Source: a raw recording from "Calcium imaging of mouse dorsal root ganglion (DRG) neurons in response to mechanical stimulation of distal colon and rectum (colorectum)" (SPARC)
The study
The authors record colorectal sensory neurons in thoracolumbar and lumbosacral DRGs ex vivo, applying distension, mucosal shear and chemical stimuli to the attached colorectum, to characterise their sensitivity and locations.

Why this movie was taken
It is one of many routine recordings, not chosen for its content, and may be uneventful. It shows the T13 ganglion of a male mouse, 23 weeks, zymosan group. The stimulus, read from the file name, is fluid flow along the colorectal lining (mucosal shear); onset times are not recorded. VGLUT2 sensory neurons express GCaMP6f (brighter when calcium rises); only a small share of a ganglion's neurons serve the colon. Widefield; 175 frames, one in 12 of 2100 kept, over about 35 s (timed from this mouse's other recordings), so brief events can be missed. Scale not recorded. Top: fluorescence as deposited, reduced in size. Bottom: same field, aligned, each spot's rise over its baseline relative to its surroundings (black none, white 4%), lightly smoothed. It hides field-wide changes; focus shifts, movement or drifting debris can light it up, and rings or crescents when tissue shifts are probably dust.

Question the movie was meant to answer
Do any neurons in this ganglion change calcium during the recording with mucosal shear, and if so which, where and when?

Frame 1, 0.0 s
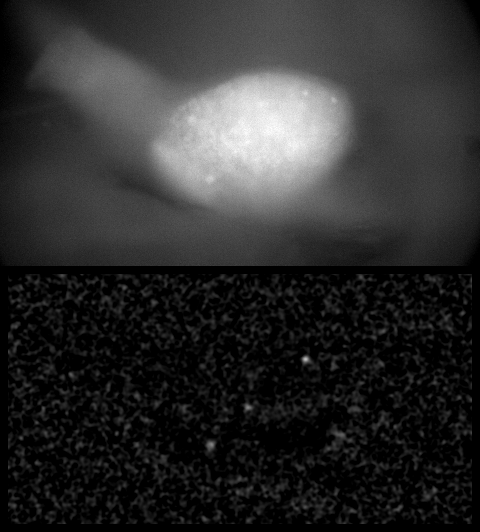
This T13 dorsal root ganglion packs the cell bodies of sensory neurons whose axons run out to peripheral tissues and in to the spinal cord; the paler trunk leaving one end is probably its nerve or root. A few of these neurons innervate the colorectum. Fluid flowing along the lining should deform their endings, open mechanically gated channels and, if threshold is reached, send spikes toward the cord. Spikes that invade the soma open voltage-gated calcium channels, so GCaMP6f brightens quickly and dims over a second or so as calcium is cleared. The experiment asks which somata report shear; zymosan, used elsewhere to sensitise colonic afferents, could lower their thresholds.

Most of the ganglion is now quiet, its glow being resting GCaMP6f blurred from many depths. Three compact spots stand above their baselines: one near the margin far from the trunk, one mid-ganglion and one near the side margin closer to the trunk. The two marginal spots match bright, soma-like points in the raw image, so calcium is probably raised there, through ongoing firing or recovery from earlier spikes. Another bright point near the far end shows no clear rise, so brightness alone is not activity. One frame cannot tie any of this to shear, and early bleaching or a focus shift could contribute.

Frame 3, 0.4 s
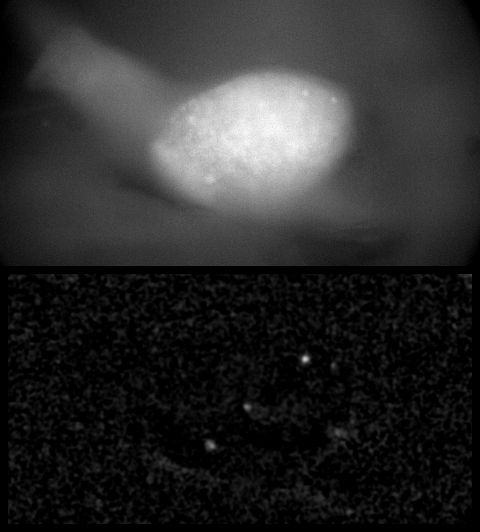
The same three neurons or spots keep their signal above baseline with no clear fall over 0.4 s, so calcium is probably being held up rather than collapsing after one spike. Repeated firing would do this, each spike adding calcium before the last load is pumped out. Slow clearance from a larger earlier burst would look the same over so short a window, as would a baseline that later drifts down through bleaching or a focus change.

The bright soma-like point near the far end, which I called inactive, now carries a faint, slightly elongated rise. It is much weaker than its neighbour and sits on a sharp bright feature, so a tiny tissue shift could produce it. The diffuse patch at the far margin and the faint band along the ganglion's edge are too broad for single somata and also suggest slight movement. No neuron shows a clear new onset, so nothing yet points to shear.

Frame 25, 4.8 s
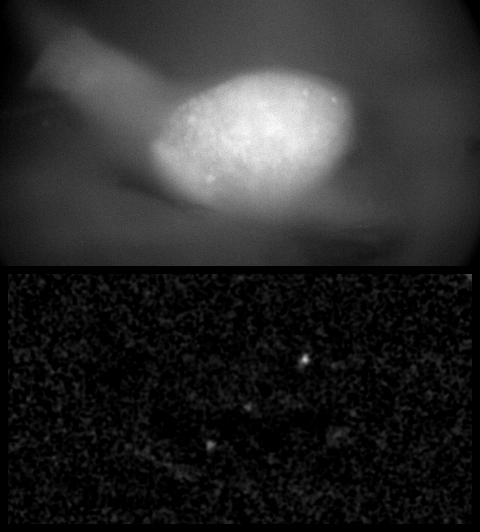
The neuron near the far margin still holds its signal above baseline after almost 5 s. A single spike's GCaMP6f signal would normally have faded by then, so repeated firing or slow calcium clearance fits better, although a baseline that drifts down later could still mimic it. From 4.0 s its signal spreads toward the ganglion interior, still present at 4.8 s. A deeper neighbour may be starting to load calcium, but slight defocus or a shift of this bright soma could do the same. The neuron at the side margin also stays raised, somewhat weaker than at the start.

The mid-ganglion spot is less convincing as a neuron than I first suggested: it nearly vanishes around 4.0 s and returns faintly at 4.8 s, in step with the broad patch at the far margin. That patch peaks at 1.2 s and subsides, as expected of tissue movement. The faint far-end point only flickers. No clear, abrupt onset marks a shear response.

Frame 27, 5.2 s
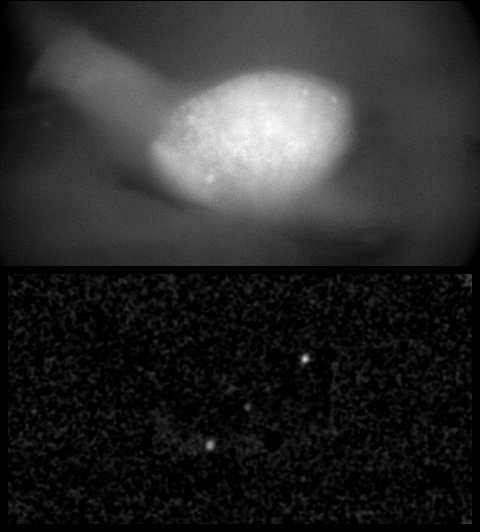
The ganglion, almost still until now, begins to jerk slightly from about 4.6 s, probably because fluid has reached the attached gut and is tugging on the tissue. Other recordings of this ganglion also start to shake about 5 s in, under shear and under distension, so the shaking probably marks stimulus delivery, although a gut contraction could do the same.

The side-margin neuron regains signal in these moments while the far-margin neuron stays high. A few added spikes could do this, but its fluorescence gains less than 1% against its surroundings, and a broad haze appears around it as the patch at the far margin fades. No group of somata should brighten that diffusely, so movement explains it better than a shear response.

The far-margin neuron's spread toward the interior is essentially gone by 5.2 s, leaving one compact soma, which weakens the idea of a neighbour steadily loading calcium. The mid-ganglion spot stays faintly raised after the far-margin patch fades, so a dim, deeper neuron is plausible. A first trace of calcium also appears between these two at 5.2 s, too faint to call yet.

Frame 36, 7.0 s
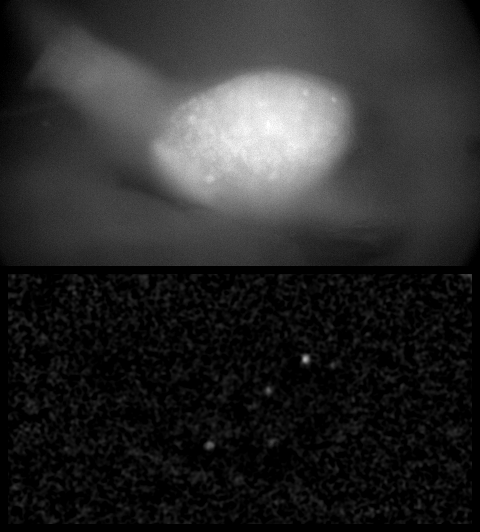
Two neurons load calcium within about two seconds of the ganglion starting to shake. The fourth neuron, deep between the mid-ganglion spot and the far-margin neuron, is faint at 5.2 s and clear by 5.6 s. Its fluorescence reaches about 4% above its starting level and is only slightly lower at 7.0 s, as a burst opening soma calcium channels would produce. A larger response comes from a neuron near the same side margin as the first side-margin cell but farther from the trunk. It starts at about 5.8 s, is half complete by 6.4 s and stands about 8% up by 7.0 s, when a newly bright soma appears in the raw image. The relative measure shows it only as a faint spot, so it understates this cell.

The shaking alone changes this soma by about half a percent and resting somata elsewhere hold within 1%, so movement does not explain either rise. In other work, mucosal afferents are mostly silent at rest and fire when the mucosa is lightly stroked (PMC6288476). These onsets suit that, but chance spontaneous firing remains possible.

The first side-margin neuron loses a little signal from about 5.6 s, and the original mid-ganglion spot is nearly gone by 6.8 s.

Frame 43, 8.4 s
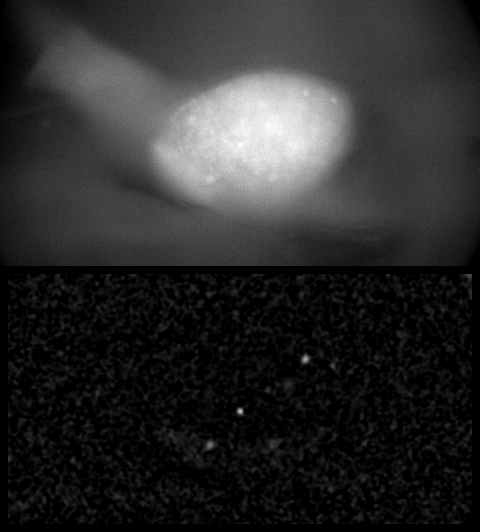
A neuron in the middle of the ganglion is now loading calcium, the third onset since the ganglion began to shake. It is faint at 8.0 s, stronger at 8.2 s and brighter than any other soma in the relative measure at 8.4 s, when a sharp new point also stands out in the raw image. A climb over about 0.4 s suggests several spikes, each adding calcium before the last load is cleared. It stays in place while the far-margin neuron holds steady, which argues against drifting debris or a focus shift. It lies a little over one soma width from the original mid-ganglion spot, so it is a neighbour of that cell rather than the same one. Shear is a possible trigger, about 3.5 s after the shaking started.

The fourth neuron's relative signal fades by 8.4 s, but its fluorescence remains about 3% above its start, so calcium is only partly cleared. The side-margin cell farther from the trunk looks weak and diffuse against the haze, yet its soma stays about 8% brighter than at the start; it is holding calcium through continued firing or slow clearance. Haze beside the other side-margin neuron at 8.4 s probably reflects slight tissue movement.

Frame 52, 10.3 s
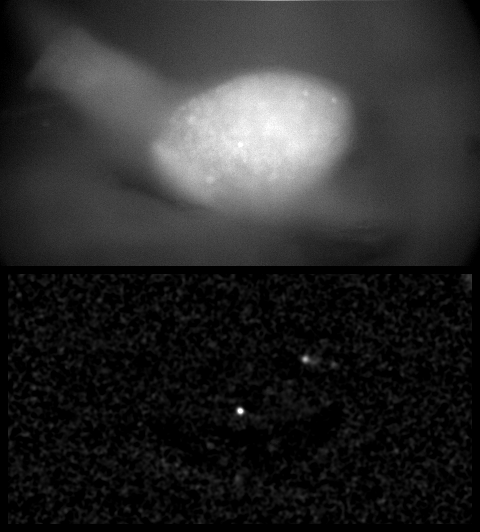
The mid-ganglion neuron keeps loading calcium and then holds it. Its signal reaches the 4% display ceiling by about 8.9 to 9.1 s and stays there or close to it through 10.3 s; the raw fluorescence levels off about 7% above its starting value. One spike's GCaMP6f signal should have begun to fade by then; a train of spikes whose calcium entry keeps pace with clearance fits better. An afferent firing throughout maintained shear would do this, but so would a spontaneous burst.

The side-margin cell farther from the trunk also holds its calcium, still about 7 to 8% above its start, although the relative measure lets it sink into the haze. The fourth neuron dims to about half its earlier rise by 9.5 to 10.1 s, as spikes slow and clearance gains.

The first side-margin neuron fades gradually and is nearly at baseline by 10.1 s, consistent with calcium clearance, though slight defocus could contribute. By 10.3 s a broad crescent along that margin drops below baseline, so the tissue has probably shifted, which best explains the smear beside the far-margin neuron. The mid-ganglion neuron stays compact and in place, so movement is unlikely to explain its rise.

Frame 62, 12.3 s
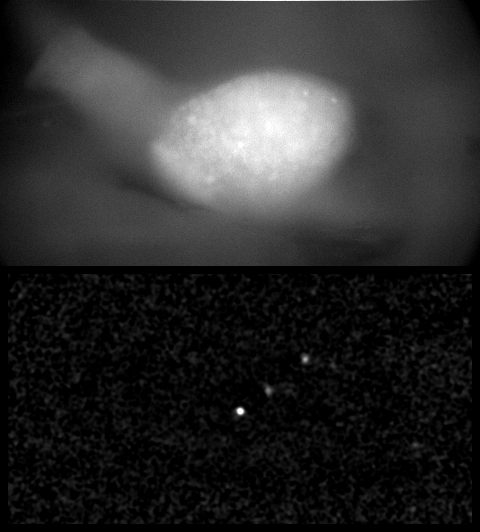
The fourth neuron, deep between the mid-ganglion and far-margin somata, probably fires faster again. Its fluorescence, down to about 2% above its start at 10 s, climbs to about 4% by 11.3 s and holds to 12.3 s. Unlike its first quick rise, this build-up is gradual and then held, as expected if a low rate of spikes adds calcium slightly faster than it is cleared. Diffuse haze beside it may be out-of-focus light or slight movement, so its exact size is uncertain.

The mid-ganglion neuron stays at or near the display ceiling, with its raw fluorescence steady about 7% up, now almost 4 s after its onset. A level plateau favours repeated firing over slow clearance of one large load, which should decline.

The side-margin cell farther from the trunk is lost in the below-baseline crescent of the relative measure, but its soma remains a bright point in the raw image. Its rise eases only slightly, to about 6.5%, so it is still holding calcium. The far-margin neuron stays raised, while its smear and the far-end point fade by 11.3 s as the crescent clears, supporting movement as their cause. None of these can yet be tied securely to shear.

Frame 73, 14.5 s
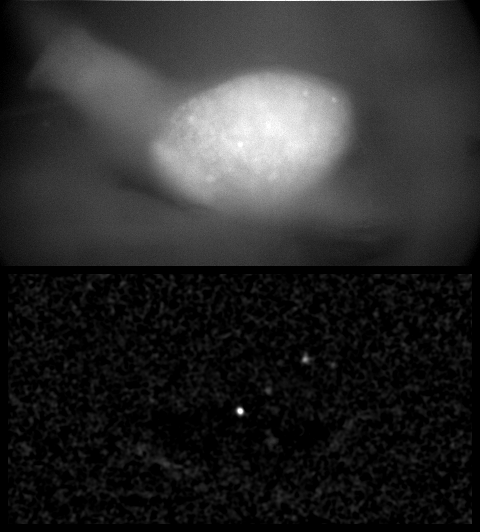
The side-margin neuron farther from the trunk, already holding calcium, probably fires an extra burst. Its fluorescence, about 6.5% above its starting level at 12 s, climbs from about 12.5 s to roughly 9% by 13.1 to 13.7 s, then settles near 8% by 14.5 s. In the relative measure this looks like a spot that appears and almost vanishes, but the soma never returns to its resting level. A few spikes added to a maintained load, then partly cleared, would do this. Its broad, slightly elongated outline suggests a soma a little below focus. Faint arcs and below-baseline patches along that margin at 14.5 s show that movement exaggerates the final drop.

The fourth neuron slips from about 4% to 3% above its start by 14.3 s, so its firing has probably slowed rather than stopped. The mid-ganglion neuron remains at the ceiling about 6 s after onset, favouring continued firing. Three neurons therefore hold raised calcium together while fluctuating on different schedules. A shared maintained stimulus filtered by different thresholds and adaptation could do this, as could independent firing.

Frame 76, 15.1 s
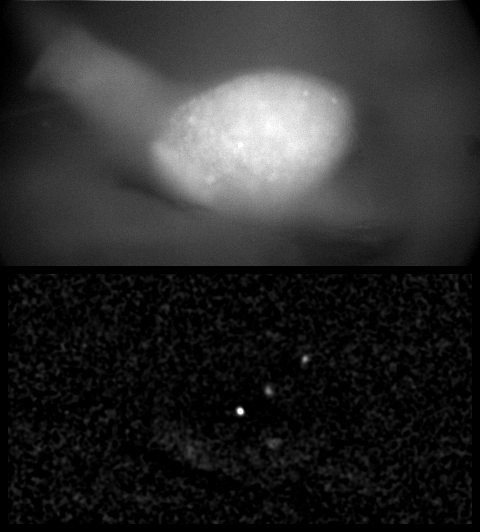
The fourth neuron, deep between the mid-ganglion and far-margin somata, probably fires again. Its calcium signal, weak at 14.5 s, climbs through 14.7 s to a clear compact spot by 14.9 s and holds at 15.1 s. This is its third rise, so it seems to fire in repeated bouts with calcium only partly cleared between them. That could be an irregular response to continuing flow or spontaneous bursting. The mid-ganglion neuron stays at the display ceiling, while the far-margin neuron remains raised, perhaps slightly weaker.

The side-margin neuron farther from the trunk shows again as a faint, broad signal by 14.9 to 15.1 s, but its soma has stayed about 8% brighter than at the start throughout, so this is a return of contrast rather than a new burst. A diffuse band also brightens along the side margin nearer the trunk, with a below-baseline strip outside it, as tissue movement would produce. The fourth neuron's rise began before that band brightened and is compact, so movement explains it less well.

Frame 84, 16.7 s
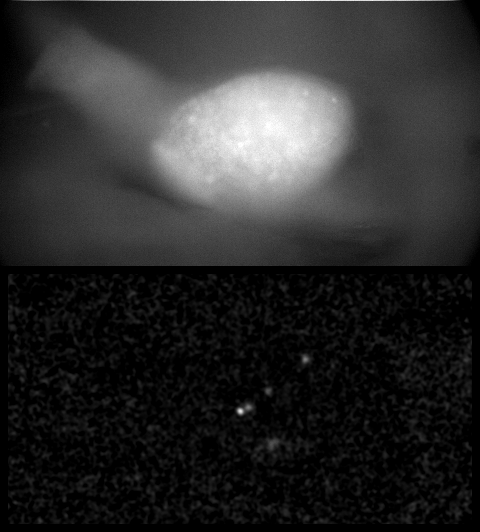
The neuron just beside the mid-ganglion neuron, on its far-margin side, probably starts firing again. Its calcium signal is barely visible at 16.1 s, clear by 16.5 s and held at 16.7 s, a climb over roughly half a second that fits a few spikes. It lies exactly where the first mid-ganglion spot sat at the start of the recording, so this is probably that same cell, recurrently active. The brighter soma stays compact and in place while this softer spot appears, so a shift of that soma is unlikely.

The mid-ganglion neuron itself weakens: its signal shrinks and slips below the display ceiling by 16.7 s, and its raw point is less prominent. About 8 s after onset, its firing has probably slowed enough for clearance to win. The fourth neuron also fades slowly, ending its third bout. The side-margin neuron farther from the trunk keeps its high calcium, about 8 to 9% above its start, while the movement-like band nearby comes and goes, so that band is not the source of its signal. The tissue is still shaking, so if flow drives these cells they are adapting at different rates.

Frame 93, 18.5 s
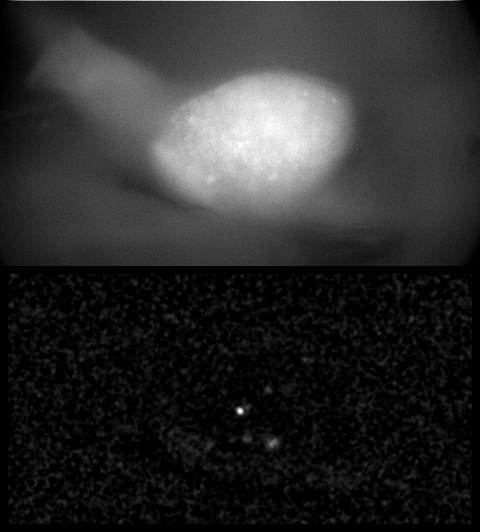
The mid-ganglion neuron probably fires a fresh burst. Its calcium keeps falling to a low at 17.3 s, recovers from 17.7 s and reaches the display ceiling again by 18.5 s, where its raw point sharpens. The earlier decline was therefore a pause or slowing, not the end of its activity. Its neighbour fades from about 17.3 s to a trace, as expected of a short burst followed by clearance, though the brightening soma may depress this local measure.

Another neuron probably joins, between the mid-ganglion neuron and the side margin: a soft spot, faint at 16.9 s, is clear by 17.3 s and persists, suggesting modest firing below focus. The nearby side-margin cell farther from the trunk stays raised and becomes more compact.

The far-margin neuron, raised since the start, dims stepwise almost to baseline. Its firing may have stopped, but a slight focus shift could contribute, since movement-like haze returns along the side margin at 18.5 s. These opposing changes still reveal no common shear onset.

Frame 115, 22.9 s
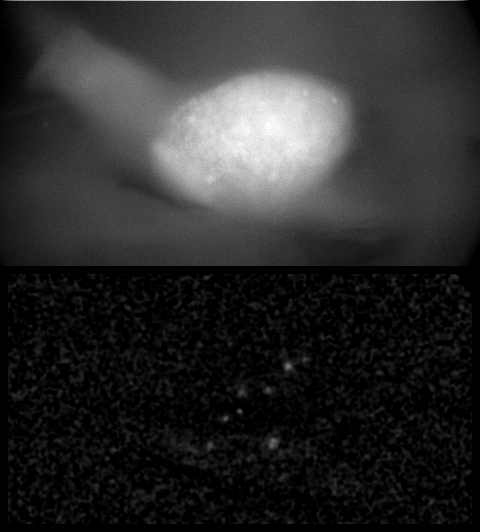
At least two more neurons probably begin firing as the mid-ganglion neuron's second burst ends. One, between the fourth and far-margin neurons, shows a trace of calcium at 19.3 s, is clear by 19.9 to 20.7 s and stays raised to 22.9 s. A softer, probably deeper one, beside the mid-ganglion soma on the side away from the side-margin cells, appears by 19.9 s and persists. Signals held for about 3 s fit repeated spikes. Their nearly matched starts could reflect shared drive, but the mid-ganglion neuron falls from the ceiling to a weak point over the same period, so shear remains unproven.

The fourth neuron returns by 22.1 s, probably a further bout. A compact spot trunkward of the mid-ganglion neuron is new at 22.9 s and needs later frames.

The first side-margin neuron brightens with the neighbouring haze at 20.7 and 22.1 s and vanishes with it at 21.5 s, so some of the changes I earlier read as its firing or calcium clearance may have been movement.

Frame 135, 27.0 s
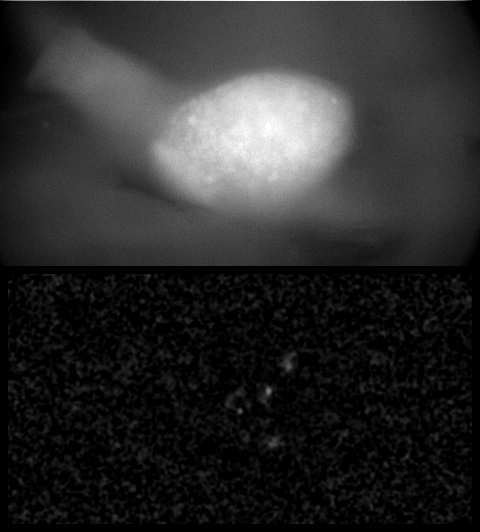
The mid-ganglion neuron probably fires a third burst. Its calcium signal, weak at 22.9 s, is strong by 23.5 to 23.9 s, is held to about 25.5 s, then falls by 26.4 s and is faint at 27.0 s. About two seconds of sustained signal fits repeated spikes followed by clearance. The fourth neuron dims to roughly half its rise by 24.3 to 24.9 s, then returns by 25.5 s and is strongest near 26.4 s, as the mid-ganglion cell declines. These staggered bouts could be independent firing, or cells with different thresholds and adaptation under one stimulus.

The ganglion's rapid shaking stops at about 26.6 s and the tissue settles slightly displaced. If the shaking tracks flow, flow has probably just ended after about 22 s. The shift also softens the raw somata at 27.0 s and may deepen the last fall.

The neuron between the fourth and far-margin cells stays raised. The side-margin cell farther from the trunk seems to dip at 24.9 s amid the broad marginal band, but its soma stays about 8 to 9% up, so movement explains that dip. The supposed deeper neuron beside the mid-ganglion soma becomes an arc, then part of a partial ring, so I doubt it was a firing cell. The compact trunkward spot, about 2% at its peak near 22.9 s, fades over the next second or so, as a few spikes in one cell would.

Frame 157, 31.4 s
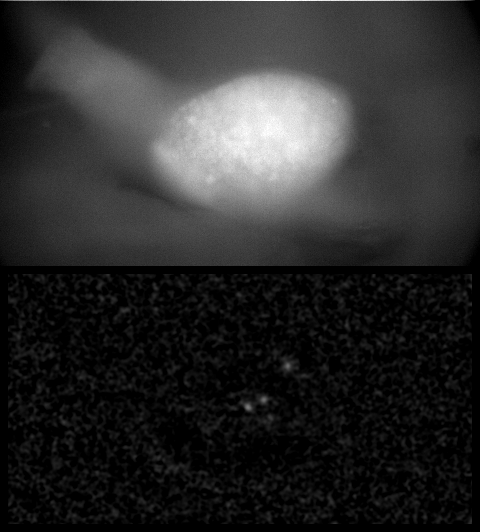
With the shaking over, the neurons that had been active unload calcium at different speeds. The strong mid-ganglion neuron is almost back at its starting level by 29 to 30 s, and the fourth neuron falls from about 4% to 2.5%. The side-margin cell farther from the trunk declines only from about 8% to 7%; it disappears from the relative measure at 31.4 s because a below-baseline patch covers it, not because its calcium has cleared. This slow unloading fits a stimulus that has stopped, but the cells had been fluctuating before.

Other neurons fire after the movement ends. A compact mid-ganglion spot trunkward of neither earlier soma but nearer the far side-margin cell rises by about 2% near 28 s and fades within about a second. The far-margin neuron recovers by about 5% at the same time, then falls again. Then two mid-ganglion neighbours hold clear signals by 30.6 s. One builds slowly from about 27 s and is clear by 29.4 s; the other rises faster, from 29.2 to 30.2 s, and sits where the first mid-ganglion spot and the neighbour active at 16.5 s lay, so it is probably that recurrent cell. Their starts differ, so they need not share a drive.

The neuron nearer the far margin stays raised, now for over 11 s, fitting sustained firing or slow clearance.

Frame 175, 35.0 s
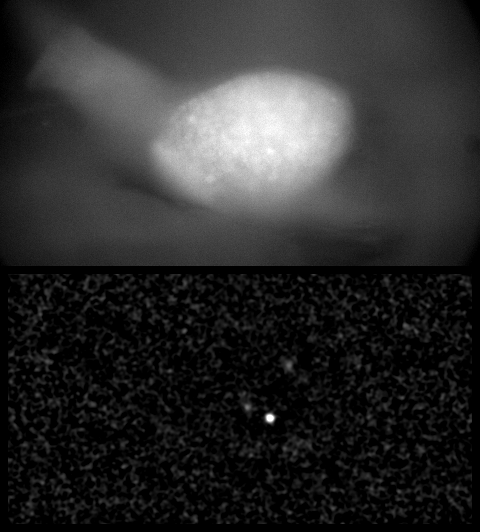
Another neuron in the middle of the ganglion fires strongly as the recording ends. It lies just beside the pair that rose around 30 s, exactly where a brief weak signal appeared at 28 s, so it is probably that cell firing again. Its calcium wavers at about 1% until 32.6 s, is clear by 33.2 s, then climbs to the display ceiling by 35.0 s, with a sharp point in the raw image and raw fluorescence about 8 to 9% above its start. A climb lasting about 2 s fits a continuing, perhaps accelerating, spike train. Its neighbours do not rise with it, so general movement is an unlikely cause. The strong rise comes more than 6 s after the ganglion stopped its sustained shaking, which makes continuing flow an unlikely trigger; an after-discharge or spontaneous firing fits better.

Of the pair, the soma nearer the far margin fades into background by 35.0 s while its partner keeps its signal. This divergence weakens the case for shared drive. The neuron nearer the far margin stays raised by about 2%. The side-margin cell farther from the trunk falls to about 5% above its start, still incompletely cleared, and the fourth neuron is back near its starting level.

Several neurons therefore changed calcium: three soon after the shaking began, others later or after it ended. Without recorded onset times, shear is likely for the first group at most.

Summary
Sensory neurons in this T13 ganglion carry signals from peripheral tissues toward the cord. Spikes reaching the soma open calcium channels and brighten GCaMP6f; clearance dims it again. Most somata showed no resolvable change. Three cells seemed raised from the start; the far-margin one later lost about 10% of its brightness. The ganglion began to jerk at about 4.6 s and stopped at about 26.6 s, probably marking flow through the gut. Three neurons loaded calcium soon after the jerking began: the deep fourth neuron (from 5.0 to 5.2 s, about 4%), the side-margin cell farther from the trunk (from 5.8 s, 8 to 9%, held throughout and still about 5% up at the end) and the strong mid-ganglion neuron (from 8.0 s, about 7%, with further bursts near 18 and 24 s). Once the jerking stopped, the strong cell and then the fourth returned to baseline and the side-margin cell declined slowly. Another neuron held calcium from 19.5 s to the end, and a further one rose from 33 s to about 8 to 9%. Movement caused the marginal haze and the side-margin cell's apparent disappearances.

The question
The movie answers partly. Neurons do change calcium: most clearly the side-margin cell farther from the trunk, the strong mid-ganglion neuron, the fourth neuron and the late-firing cell. All are compact and stay in place, and resting somata nearby change by less than 1%. Shear is a likely cause for the first three. None of the three had a sustained rise before the jerking, all began within about 3.5 s of it, and none showed a comparable rise during distension in the closely matching field of a second recording. A second shear run, in what appears to be another focal plane, also jerks from 4.8 s to about 27 s and has a strong cell active over nearly the same period. This remains an inference: flow onset is not recorded, only three cells are involved, and distension runs show some cells firing before any jerking, so spontaneous activity is present. The late cell's main rise followed the probable end of flow. Which cells innervate the colon is not shown.

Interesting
1. The three early cells behave differently: one holds its calcium, one bursts repeatedly and one fluctuates. In other work, afferents that answer shear but not distension are classed as mucosal (PMC6513768), and mucosal afferents typically give brief bursts (PMC6288476). Responses lasting many seconds could reflect pulsing flow, sensitisation after zymosan or slow clearance. The fourth cell's class is doubtful, because a soma at the same place responded to distension in another apparent plane. Confidence is high for the responses, low to moderate for the class. Repeat flow with a recorded valve signal, and in saline-treated mice.

2. The initial mid-ganglion spot, the neighbour that rises at 16.5 s and one of the pair that rises near 30 s occupy the same place, so they are probably one recurrently active cell, a little over one soma width from the strong neuron. Its rises do not follow the probable flow period, so it may fire spontaneously. Confidence is moderate to high for identity, low for cause. Recordings without flow would test it.

3. The late cell flickers near 28 s and climbs from 33 s, more than 6 s after the jerking stops. An after-discharge, a response to the gut refilling or emptying, or chance could explain it. Confidence in the rise is high, in the cause low. Longer recordings after flow would separate these.

